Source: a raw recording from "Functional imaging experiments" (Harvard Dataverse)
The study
27 tethered flies express GCaMP6s and tdTomato in one mushroom body output neuron type (MBON03, MBON04 or MBON22). Each is imaged by two-photon microscopy in five 5-min trials: alone, before, during, and 1 h and 2 h after a second fly enters. Housing (single or group) is inferred from file labels.

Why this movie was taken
It is trial 5 of one head-fixed adult female on an air-supported ball, inferred group-housed, with the second fly still present; trial 1, alone, is the control. Neurites of MBON03 (MBON-beta'2mp) are shown in three panels of one field: top, GCaMP6s (green, calcium); middle, GCaMP6s dF/F, black (0 or less) to pale yellow (2 or more), F0 being each pixel's 20th percentile; bottom, tdTomato (magenta, calcium-insensitive). Single plane, 0.311 µm/pixel, orientation unknown; 300 frames 1.00 s apart, each the mean of 8 raw frames, aligned on tdTomato and smoothed. No timed stimulus; walking and encounters are not shown. Focal drift, deformation and bleaching are uncorrected, so changes shared with tdTomato may not be calcium. The authors excluded the first minute because laser-scanning onset appeared to affect fluorescence. Brightness is not comparable between movies.

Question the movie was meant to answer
What does calcium in MBON03 neurites do, if anything, during this trial, and does tdTomato change with it?

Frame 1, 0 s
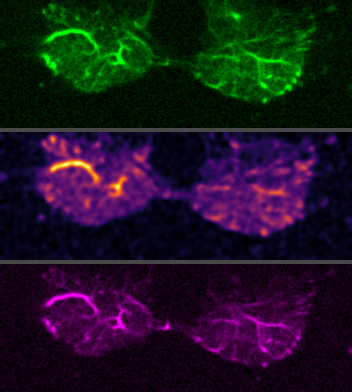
MBON03 is a glutamatergic mushroom body output neuron, one per hemisphere, whose dendrite crosses to fill the beta'2mp compartment of the opposite side (PMC4273437). From other work, Kenyon cells excite it there with acetylcholine and local dopamine neurons adjust those synapses; activating it together with related glutamatergic output neurons repels flies and promotes wakefulness (PMC4273436). The frame catches two neurite arbors, probably one dendrite from each hemisphere's cell, each with thick branches feeding a fine mesh and joined by a thin process that probably carries a neurite across the midline. The experiment asks whether calcium in these arbors shifts spontaneously or in bouts two hours into company. Without recorded encounters, though, no change can be tied to a particular social event.

At the start, GCaMP6s dF/F is raised through the mesh of both arbors and approaches the top of the scale in one arbor's curved thick neurite and a neighbouring branch point. This could be a calcium elevation spanning both cells. However, those two branches are also among the brightest in tdTomato, so they may simply be well in focus. The same fly's earlier trials, including the one alone, also begin high, so a response to scan onset is likely and elevated spontaneous or social activity remains unproven.

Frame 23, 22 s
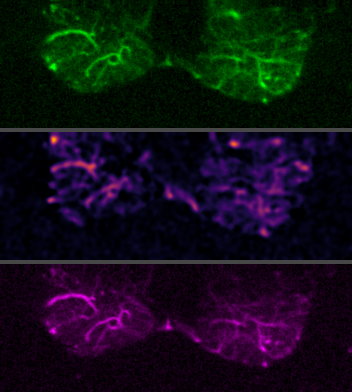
MBON03 starts the trial with its highest signal, then calcium probably drains from both arbors over about 20 s. GCaMP6s dF/F climbs through the mesh and thick branches of both sides to a peak near 3 s. The abrupt loss at 6 s is mostly the brain leaving the plane, because tdTomato dims and other branches appear; at 7 s, back in the plane of 0 s, both meshes are as raised as at the start. In the plane of 4 s, seen again at 20 s, tdTomato is almost unchanged, yet GCaMP6s is lower by about a third in the ring-neurite arbor and by a seventh in its partner with the kinked thick neurite, which holds a plateau longer.

At 21-22 s the brain shifts again and the mesh drops close to its low baseline on both sides. That step is partly displacement, since a looped branch has replaced the curved neurite.

An early high followed by decay also opens this fly's four earlier trials, including the one alone, so scan onset probably contributes much of it. The decay is slower here, leaving room for real activity, perhaps from shared Kenyon cell drive. All of this lies within the minute the authors excluded.

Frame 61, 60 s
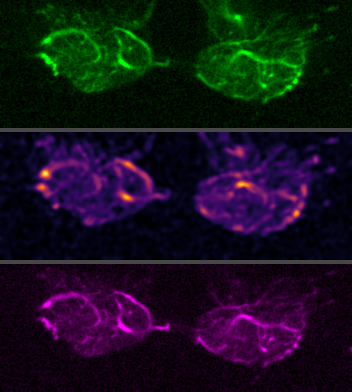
MBON03 calcium falls to a trough near 47 s and then recovers, a rise that focus explains poorly. The same branches, including the ring-shaped neurite and the thick process in the other arbor, are in the plane at 28, 39, 47, 54 and 60 s with similar tdTomato. GCaMP6s dF/F in the fine mesh is raised in both arbors at 28 s, stronger in the ring-neurite arbor alone at 38-39 s, almost absent at 47 s and raised again on both sides by 60 s, with GCaMP6s about 40% above the trough. A recovery this late also fits poorly with a decaying laser-onset artefact. The thick branches keep a weak signal even at the trough, so part of it reflects being in focus.

At 54 s the ring-neurite arbor's mesh has already risen while the other's centre is still low. With the one-sided rise at 38-39 s, this weakens the idea of tightly coupled sides. Fluctuating Kenyon cell input or changing arousal could drive such swings, but neither is measured.

Between these views the brain jumps to deeper or shallower planes at about 29, 42, 49 and 56 s, and the near-dark arbors then are largely displacement.

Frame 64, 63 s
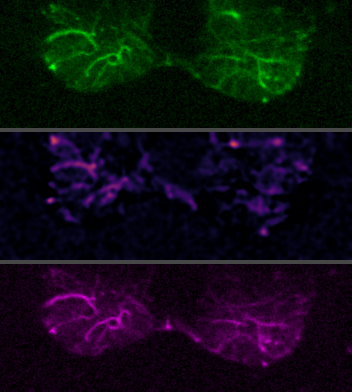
MBON03 probably did not lose its calcium all at once here; the brain moved under the focal plane. From 60 to 61 s both arbors hold the recovered level in nearly the same branches. By 62 s dF/F peaks in the thick neurites, but the kinked one also sharpens and changes shape in tdTomato, so the tissue was probably already shifting. One second later tdTomato shows different branches in both arbors, including a small coiled neurite, while dF/F falls almost everywhere. GCaMP6s usually takes about a second or more to decay, so so large a drop in one frame, with such a change of anatomy, fits displacement better than silencing. A simultaneous calcium fall cannot be excluded.

A body or proboscis movement could have displaced the brain, but none is recorded. The new plane catches a nearly continuous process linking the arbors, supporting the suggested midline crossing; its raised dF/F mainly reflects its arrival in focus.

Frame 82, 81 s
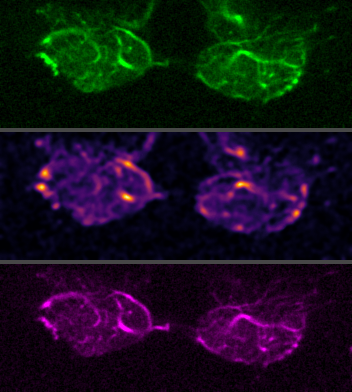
The two MBON03 arbors raise calcium one after the other, the clearest sign so far that their activity can separate between sides. At 75 s both meshes are low. By 78 s dF/F has risen through the whole mesh of the arbor with the branched thick process, while the other arbor's mesh stays low, although tdTomato shows largely the same branches and no matching brightening. The second arbor's mesh has risen by 81 s.

The brain is still moving between planes, but 69 and 81 s catch nearly the same one. Thick neurites are bright in dF/F both times, so much of that is focus. The later-rising arbor's mesh is clearly higher at 81 s, which focus explains poorly; the first arbor's differs less and may already be falling from 78 s.

If each arbor belongs to one hemisphere's MBON03, unequal Kenyon cell drive or local dopamine could stagger them, with any coupling too weak to enforce synchrony. The low meshes at 72 and 75 s, after further plane changes, make a real calcium fall alongside the 63 s displacement more plausible.

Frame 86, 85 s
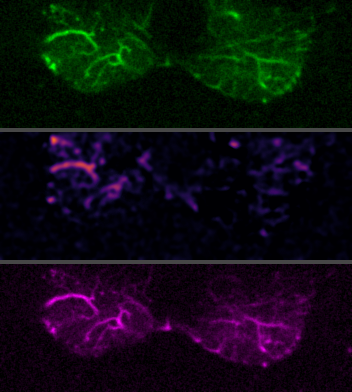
MBON03 calcium falls over about two seconds before the brain moves, so this decline cannot be blamed on displacement alone. Both meshes hold or edge up to 82 s. At 83 s dF/F drops through the mesh of the arbor with the kinked neurite, probably the one that rose first, while the other stays higher; by 84 s both have faded. tdTomato barely changes meanwhile, and the thick neurites also dim in dF/F at 84 s, showing that their signal carries calcium as well as focus. The pace suits GCaMP6s decay after excitation wanes, with the sides again slightly staggered.

At 85 s the plane jumps and the mesh nearly vanishes in dF/F, but tdTomato dims by about an eighth and GCaMP6s by only a little more, so this last step is mostly displacement. The new branches match those at 22, 56 and 63 s rather than the plane of 28 and 60 s. In this plane both meshes were more raised at 22 s, and GCaMP6s was about a tenth higher at 56 s, which fits calcium that has fallen but not a complete silence. Reduced Kenyon cell drive or a behavioural state change that also moves the brain could explain the pairing; neither is measured.

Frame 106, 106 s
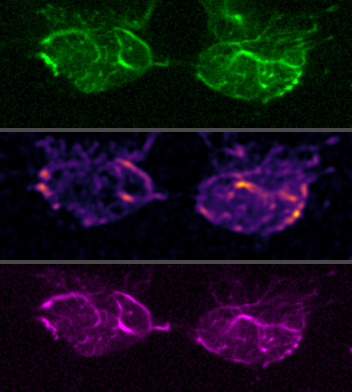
MBON03 calcium probably stays low for most of this interval, then rises mainly in the arbor with the kinked neurite. The brain keeps shifting between a few recurring planes, so the fair comparisons are within each one. In the current plane, dF/F in both meshes is modest at 88 s and lower at 96 s; by 106 s it has climbed throughout the kinked-neurite arbor but only slightly in its partner. tdTomato shows nearly the same branches at 96 and 106 s without matching brightening, which supports a calcium rise. In the 85 s plane, seen again at 99 s, both meshes remain nearly dark.

The thick neurites flare whenever this plane returns, even with a quiet mesh at 96 s, so they largely report focus. The plane also changes between 103 and 106 s, hiding the exact onset.

The same arbor probably led at 78 s, hinting at repeated side bias. Stronger local Kenyon cell drive or different dopamine tone could produce it, though slight tilt in depth remains possible.

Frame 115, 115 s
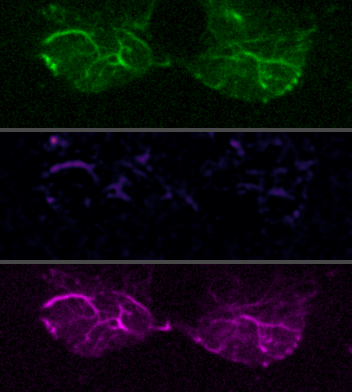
MBON03 calcium peaks around 106-107 s, then drains from both arbors over roughly six to eight seconds. The arbor without the kinked neurite edges up at 107 s, just as its partner holds or starts to fall, another slight stagger between sides. In the kinked-neurite plane, mesh dF/F then drops from 107 through 111, 112 and 113 s with nearly unchanged tdTomato. The ring-neurite plane agrees: its mesh is modestly raised at 109 s but almost absent at 115 s, though tdTomato shows largely the same branches. Two planes giving the same trend make a calcium fall much likelier than displacement alone.

The raised mesh at 109 s, where this plane was dark at 99 s, also supports the earlier rise as real. The decline outlasts the decay expected of one brief GCaMP6s transient, so excitation probably tapered, perhaps with Kenyon cell firing.

At 113 s the thick neurites brighten while the mesh fades, and the kinked one also strengthens in tdTomato, so that flare is mostly focus.

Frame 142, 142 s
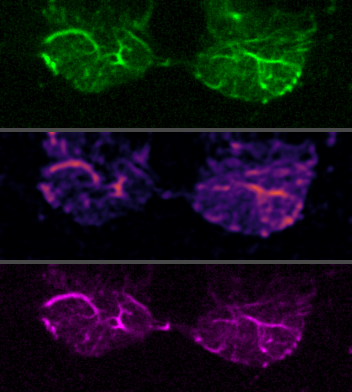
MBON03 stays mostly quiet until at least 137 s, then calcium rises in both arbors, much more strongly in the one with the kinked neurite. When that neurite's plane returns, the same arbor's mesh is modestly raised at 119 s but nearly dark at 129 and 137 s, while tdTomato shows almost the same branches. Any small activation near 119 s had therefore faded. The dim view at 124 s is mainly displacement, because tdTomato dims too.

By 142 s tdTomato largely matches 115 s, though the ring-shaped neurite is less complete, so depth differs slightly. GCaMP6s dF/F has nevertheless climbed through the leading arbor's whole mesh and, more weakly, its partner's. Thick branches rise as well without comparable tdTomato brightening, so this is probably calcium spread through the dendrites. The plane change after 137 s hides the onset.

The same side being stronger strengthens the suspected bias. Uneven Kenyon cell drive or dopamine tone could explain it, but tilt remains possible.

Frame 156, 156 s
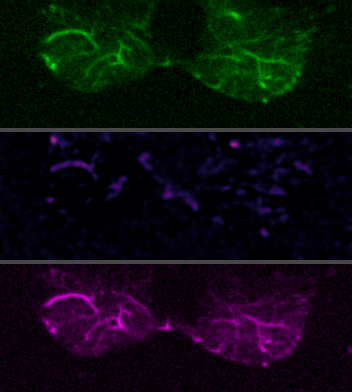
MBON03 calcium reaches both arbors strongly by 144 s, remains raised through at least 151 s, then falls away by 154-156 s. Two planes agree on the fall. In the kinked-neurite plane the mesh is bright in dF/F at 144 s but nearly dark in one arbor and weak in the other at 154 s; in the ring-neurite plane it is raised at 147 s and almost absent at 156 s. tdTomato shows nearly the same branches within each pair, without matching dimming. The kinked neurite stays near the top of the scale at 154 s despite the quiet mesh, so much of its flare is again focus.

About ten seconds of elevation suits sustained or repeated excitation better than one brief GCaMP6s transient, though changing planes could hide a dip. The kinked-neurite arbor also holds its calcium longer: at 151 s its mesh is still high while its partner's has weakened. Persistent Kenyon cell drive that wanes unevenly between sides could produce this, but the input is unmeasured.

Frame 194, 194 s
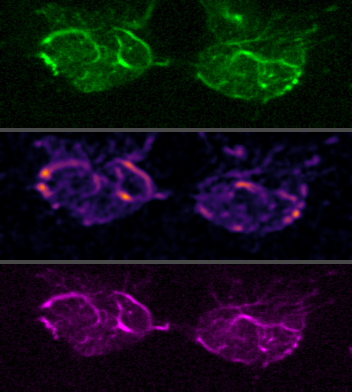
MBON03 calcium stays modestly raised in the kinked-neurite arbor at 162 and 169 s, drains from both sides by 175 s, then rises in both arbors by 194 s. From 169 to 175 s, tdTomato keeps almost the same branches and nearly the same brightness while mesh dF/F nearly vanishes. The thick neurites dim with it, so their signal is not only focus; calcium probably falls there too. This is the deepest trough so far.

The later rise also has a close comparison: tdTomato is similar at 181 and 194 s, but dF/F has spread from isolated branches through both meshes, with GCaMP6s up by about a quarter. A faint mesh at 188 s, in a plane close to the darker one at 156 s, hints that it had already begun.

The kinked-neurite arbor leads again, its mesh being clearly higher at 190-192 s. The ring-neurite arbor has caught up by 194 s, while its partner has slipped back slightly, so the sides differ in timing more than in final strength. Kenyon cell drive or dopamine tone that shifts between hemispheres could produce the stagger, though neither is measured.

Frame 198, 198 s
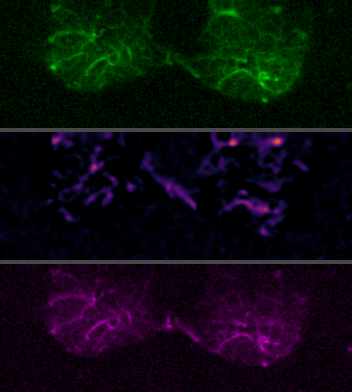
MBON03 calcium climbs steeply in both arbors to a shared peak at 196 s, just before the brain moves out of plane. dF/F brightens through both meshes over two seconds, roughly doubling on each side and ending only slightly higher in the kinked-neurite arbor. GCaMP6s rises by about a quarter to a third while tdTomato rises by a tenth, so a dendrite-wide, bilateral calcium rise is likely. The kinked neurite reaches the top of the scale but also sharpens and changes shape in tdTomato, so part of its flare is focus. After the staggered start, the sides converge; common Kenyon cell drive to both hemispheres could do this, but it is unmeasured.

By 197 s different branches are in view, yet the kinked-neurite arbor's mesh is still moderately raised. At 198 s tdTomato dims further and the midline process reappears, in a plane deeper into the same movement than at 63 s, so the near-loss of dF/F is largely displacement. Calcium may also be falling. A shared movement or arousal state could link the rise to the displacement, though at 85 s calcium fell before the brain moved.

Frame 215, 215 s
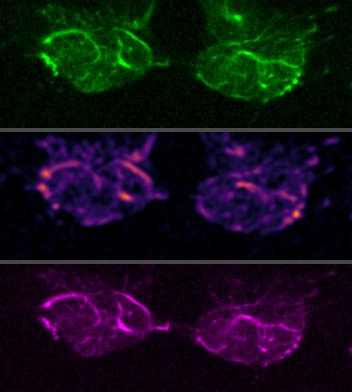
MBON03 calcium probably keeps draining until about 207-208 s, then rises again, first in the arbor with the kinked neurite and by 215 s in both. The brain is still moving between planes, but two close pairs agree on the fall. The plane with the midline process has about a fifth less GCaMP6s at 207 s than at 198 s, and the ring-neurite arbor's modest mesh at 201 s is gone at 209 s; tdTomato does not dim to match in either pair. So some calcium remained at 198 s, and displacement had hidden how much.

The kinked-neurite arbor hardly differs between 201 and 209 s, probably because it is already recovering: at 210-211 s its mesh is clearly raised while its partner's is not, and it has sunk again by 212 s. From 212 to 215 s tdTomato shows nearly the same branches at similar brightness, while GCaMP6s climbs by about a quarter on both sides, filling both meshes and strengthening in the thick neurites. At 204 s, in a similar plane, those neurites had bright spots over a weak mesh, again mostly focus.

Neither side clearly dominates at 215 s, although the kinked-neurite arbor was active first. Kenyon cell drive that starts on one side and then reaches both hemispheres is a plausible cause, but it is unmeasured.

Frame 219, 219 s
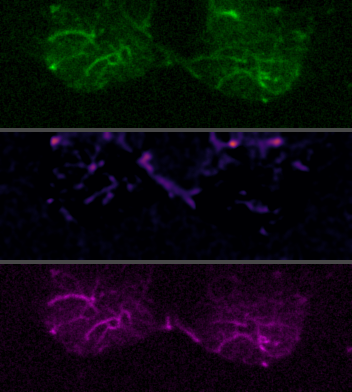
MBON03 calcium drains from both arbors before the brain moves, ending a bout that began between 212 and 215 s. Mesh dF/F weakens slightly at 216 s, breaks into patches at 217 s and is faint by 218 s, while tdTomato keeps most of the same branches without comparable dimming. The sides fall nearly together, and the pace suits GCaMP6s decay after a short burst of excitation, unlike the longer elevation near 144-151 s.

The kinked neurite flares at 217 s as its mesh fades, but tdTomato sharpens there too, so that is mostly a small focus shift. It then dims in dF/F at 218 s while staying bright in tdTomato, suggesting that calcium falls there as well.

At 219 s the plane jumps to the midline process and tdTomato dims, so this last loss is partly displacement. Calcium fell before a movement at 85 s too, whereas some remained at 198 s; waning Kenyon cell drive could accompany a change in behaviour, but the link is inconsistent and unmeasured.

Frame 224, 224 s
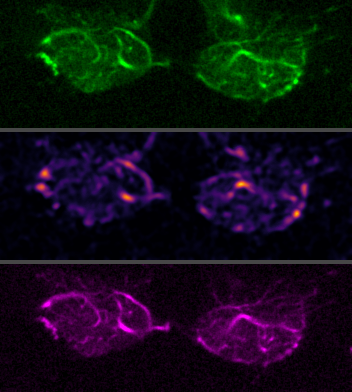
MBON03 shows a small renewed calcium rise, mostly in the arbor with the kinked neurite, while the brain moves through two planes. Mesh dF/F returns at 220 s, but tdTomato also brightens and shows different branches, so displacement explains much of that step. GCaMP6s nevertheless grows more than tdTomato, especially in the kinked-neurite arbor, and with almost the same branches in view it holds at 221 s.

At 222 s the kinked-neurite plane comes back with modest mesh dF/F in both arbors, and the level is nearly flat to 224 s. Compared with the faint mesh of 218 s, in a similar plane, GCaMP6s at 224 s is about a fifth higher in the kinked-neurite arbor and hardly changed in its partner, with no matching tdTomato rise. Both meshes are back near their level of 216 s, so the earlier bout's decay has been partly reversed.

The hot spots on the thick neurites at 224 s coincide with a sharper kinked neurite in tdTomato, so they mostly report focus. A modest return of Kenyon cell drive on one side would fit, but it is unmeasured.

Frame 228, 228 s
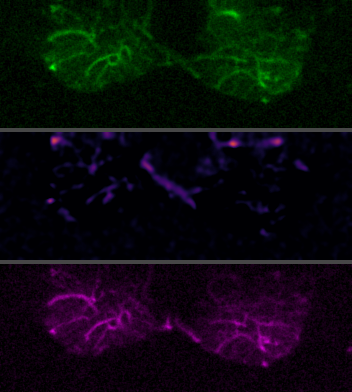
MBON03 calcium probably falls a little here, but a brain movement dominates the interval. Mesh calcium is nearly steady to 225 s. At 226 s thick neurites in both arbors flare in dF/F while parts of the mesh go dark, and the kinked neurite sharpens and changes shape in tdTomato, so this is a depth shift rather than a bout.

By 227 s tdTomato again shows most of the 224 s branches at similar brightness, though an extra branch has entered the ring-neurite arbor. dF/F is nevertheless weaker in mesh and thick neurites on both sides, which suggests a modest, bilateral calcium fall. The near-loss at 228 s is largely displacement, because tdTomato dims and the midline process returns.

A sharpened kinked neurite followed by a jump toward the midline plane also occurred at 62-63, 196-198 and 217-219 s. Such jumps have recurred throughout, most often 7-9 s apart, with a slow creep back between them. That rhythm suggests repeated muscle movement, perhaps of the proboscis or gut, rather than slow drift; empty crops contract at a similar pace, about nine times a minute (PMC5363830), but neither organ is shown. Calcium is sometimes high and sometimes low at the jump, so MBON03 activity is not clearly locked to it.

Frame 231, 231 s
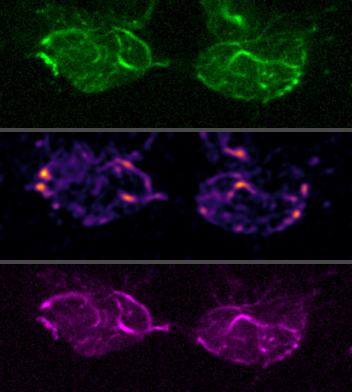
MBON03 calcium edges up slightly over two seconds, mostly in the arbor with the kinked neurite, then the brain moves back to the plane with that neurite. From 228 to 230 s tdTomato shows almost the same branches at the same brightness. dF/F in the meshes stays near zero, but GCaMP6s itself rises by nearly a tenth in the ring-neurite arbor and by about a seventh in its partner. The lack of further fading suggests calcium was no longer draining after 227 s, and fits the earlier view that the step to 228 s was largely displacement.

At 231 s dF/F reappears in both arbors within one second, but tdTomato also brightens and shows different branches. The hottest spots lie on thick neurites that are bright in tdTomato, so they mostly report focus. The meshes are modest on both sides and close to their level at 225 s in nearly the same plane, so the small fall around 227 s has been made good rather than followed by a new bout.

The brain holds one position for about three seconds and then snaps back, which suits a discrete movement better than slow drift.

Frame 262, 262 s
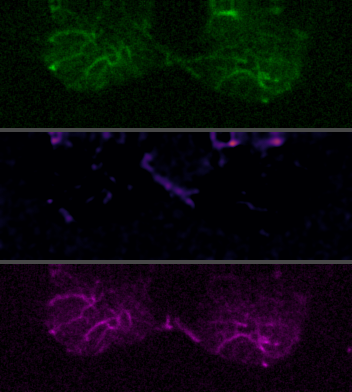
MBON03 probably produces two modest bilateral calcium rises, near 240-246 s and again near 250-253 s, both gone by 257 s. At 236, 241 and 257 s the brain returns to nearly the same plane, with most of the same tdTomato branches at similar brightness. dF/F in the mesh is weak at 236 s, spreads through both arbors at 241 s, first in the one with the kinked neurite, and is low again at 257 s.

The second rise has an even closer comparison. At 251 and 258 s tdTomato is nearly identical, yet GCaMP6s is about 30% lower at 258 s in both arbors. So although the kinked neurite sharpens at 252 s and the thick-branch flare there is partly focus, calcium is raised too. After the plane jump at 254 s the ring-neurite arbor stays above its level in the same plane at 247 s, while its partner is nearly dark. The kinked-neurite arbor therefore loses calcium first here, unlike at 151 s. Waxing and waning Kenyon cell drive would fit, but the input is unmeasured.

The near-dark arbors at 247 and 262 s follow plane changes, with tdTomato clearly dimmer at 262 s. Calcium was already low at 257 s, so quiet dendrites may contribute to the last view.

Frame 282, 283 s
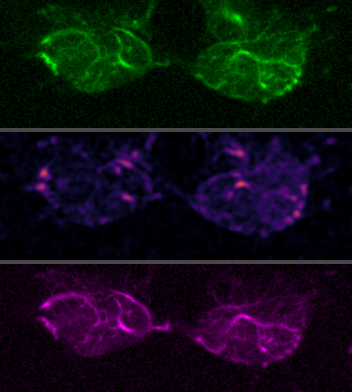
MBON03 calcium stays low until about 272 s, then builds by 283 s, again mainly in the arbor with the kinked neurite. After the brain leaves the dim midline plane, nearly the same tdTomato branches are in view at 265 and 272 s. Hot spots on the thick neurites sit over a mesh that is dark in the kinked-neurite arbor and sparse in its partner, so those flares are mostly focus over quiet dendrites.

Mesh dF/F in the kinked-neurite arbor is weakly raised by 275 s, in a shifted plane, and stays so to 279 s; by 283 s both meshes have climbed, the kinked-neurite arbor's remaining the higher. tdTomato keeps most of the same branches from 279 to 283 s without brightening, so calcium probably rises. The frame at 283 s is blurred, however, probably by movement: fine branches soften in both channels and a haze of dF/F spreads past the arbor edges. The dimming of several thick branches there is therefore no evidence of where calcium goes, and the smooth filling of the mesh is partly blur.

This revives the suspected side bias, though not as a fixed one. Uneven Kenyon cell drive could produce it; neither that nor any encounter is measured, and a small difference in tilt remains possible.

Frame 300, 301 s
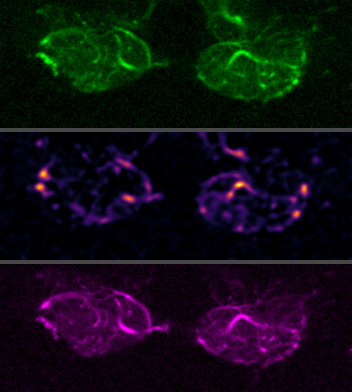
MBON03 holds its late calcium rise in the kinked-neurite arbor until at least 289 s, then loses part of it by 292 s, when the brain moves. At 286 and 289 s dF/F fills that arbor's mesh while the partner's stays weaker, though its thick branches brighten; tdTomato keeps most of the same branches. At least six seconds of elevation suits continuing excitation, probably from Kenyon cells.

At 292 s the kinked neurite sharpens in tdTomato and flares over a thinner mesh. At 196 s a similarly sharpened neurite lay in a bright mesh, with GCaMP6s about a third lower now, so reduced calcium contributes. The loss is incomplete: in nearly the same plane at 272 s the kinked-neurite arbor was dimmer still, by about 15%, whereas its partner is already back at that quiet level. Further fading from 295 to 298 s, with largely similar tdTomato branches, suggests a continuing fall, though their depth differs slightly. The flare at 301 s closely repeats 292 s and mostly marks focus returning, with the kinked-neurite mesh again modestly above 272 s.

The movie thus ends with a nearly quiet ring-neurite arbor and a low but not silent partner, after recurring, several-second calcium bouts that tdTomato does not match. Their cause, social or otherwise, remains unmeasured.

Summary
MBON03 collects Kenyon cell input in beta'2mp of the opposite hemisphere (PMC4273437) and, from other work, releases glutamate onto circuits that bias avoidance and arousal; local dopamine adjusts its input synapses. Here its two arbors, probably one per hemisphere, alternate between quiet dendrites and calcium rises lasting several seconds. Signal is highest in the first 5 s and declines over about 20 s; every earlier trial of this fly also starts high, so scan onset probably contributes. One arbor rises alone at 38-39 s, and both fall to a trough at 47 s and recover by 60 s. Further rises come at 78-83, 105-108, about 140-153 (the strongest after the first minute), 190-197, 214-216, modestly at 240-246 and 250-253, and 283-289 s, separated by quiet periods such as 85-103, 115-137, 171-176 (the deepest) and 257-272 s. The arbors mostly rise and fall together; the kinked-neurite arbor often leads or responds more strongly, but not always. It is still slightly raised at the end. Meanwhile the brain jumps between planes about every 8 s, so thick neurites flare and vanish largely with focus. Fluctuating Kenyon cell drive probably underlies the bouts, but was not measured.

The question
The movie answers largely yes for calcium: MBON03 very probably rises and falls in recurring bouts. The best evidence is mesh changes while tdTomato keeps nearly the same branches and brightness: falls at 39-47, 82-84, 107-113, 215-217 and 251-258 s, and rises at 47-60, 181-194 and 212-215 s. tdTomato shows little slow loss after the first minute, but it changes sharply, dimming by up to about 40%, whenever the brain changes plane, as at 63, 124, 198, 219, 228 and 262 s; dF/F steps there cannot be read as calcium alone. Because each pixel's F0 mixes planes, amplitudes and exact onsets stay uncertain. The same fly alone also shows slow, several-second swings in GCaMP6s relative to tdTomato, of only slightly smaller size, and some of the excess here may be movement. Recurring activity therefore does not require company, and one fly without recorded encounters cannot show whether company changes it.

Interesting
1. The arbors are strongly correlated (about 0.8 after the first minute), yet separate in timing or strength at 38, 78-81, 106, 142-153, 190-192, 210, 254 and 284-289 s. The kinked-neurite arbor is favoured in most, but its partner at 38 and 254 s, and they nearly match at 196 and 215 s. Each hemisphere's input may fluctuate partly independently. Moderate confidence, since tilt remains possible; fast volumetric imaging of both sides with Kenyon cell calcium would test it.

2. The brain creeps through depth and then snaps, most often every 7-9 s. Jumps this large are absent in this fly's alone, before and during trials and occasional at 1 h, so the movement grew over the session, whether from company, hunger, time or mounting. Its pace is near that of empty crops (about nine contractions a minute, PMC5363830), and the proboscis is another candidate. Confidence is high for recurrence, low for source. GCaMP6s relative to tdTomato changes by only about a tenth on average around the jumps, so MBON03 is not tightly locked to them. Synchronized body video, then proboscis immobilization or crop removal, could identify the source.

3. Bouts differ in length: one rises and falls within about six seconds (212-218 s), while another stays raised for ten or more (about 140-153 s). Input duration or dopamine tone may vary; elsewhere, some mushroom body dopamine neurons follow bouts of walking (PMC10168698). Low to moderate confidence, as plane changes hide onsets; simultaneous Kenyon cell or dopamine imaging with walking recorded, then acute silencing, would help.

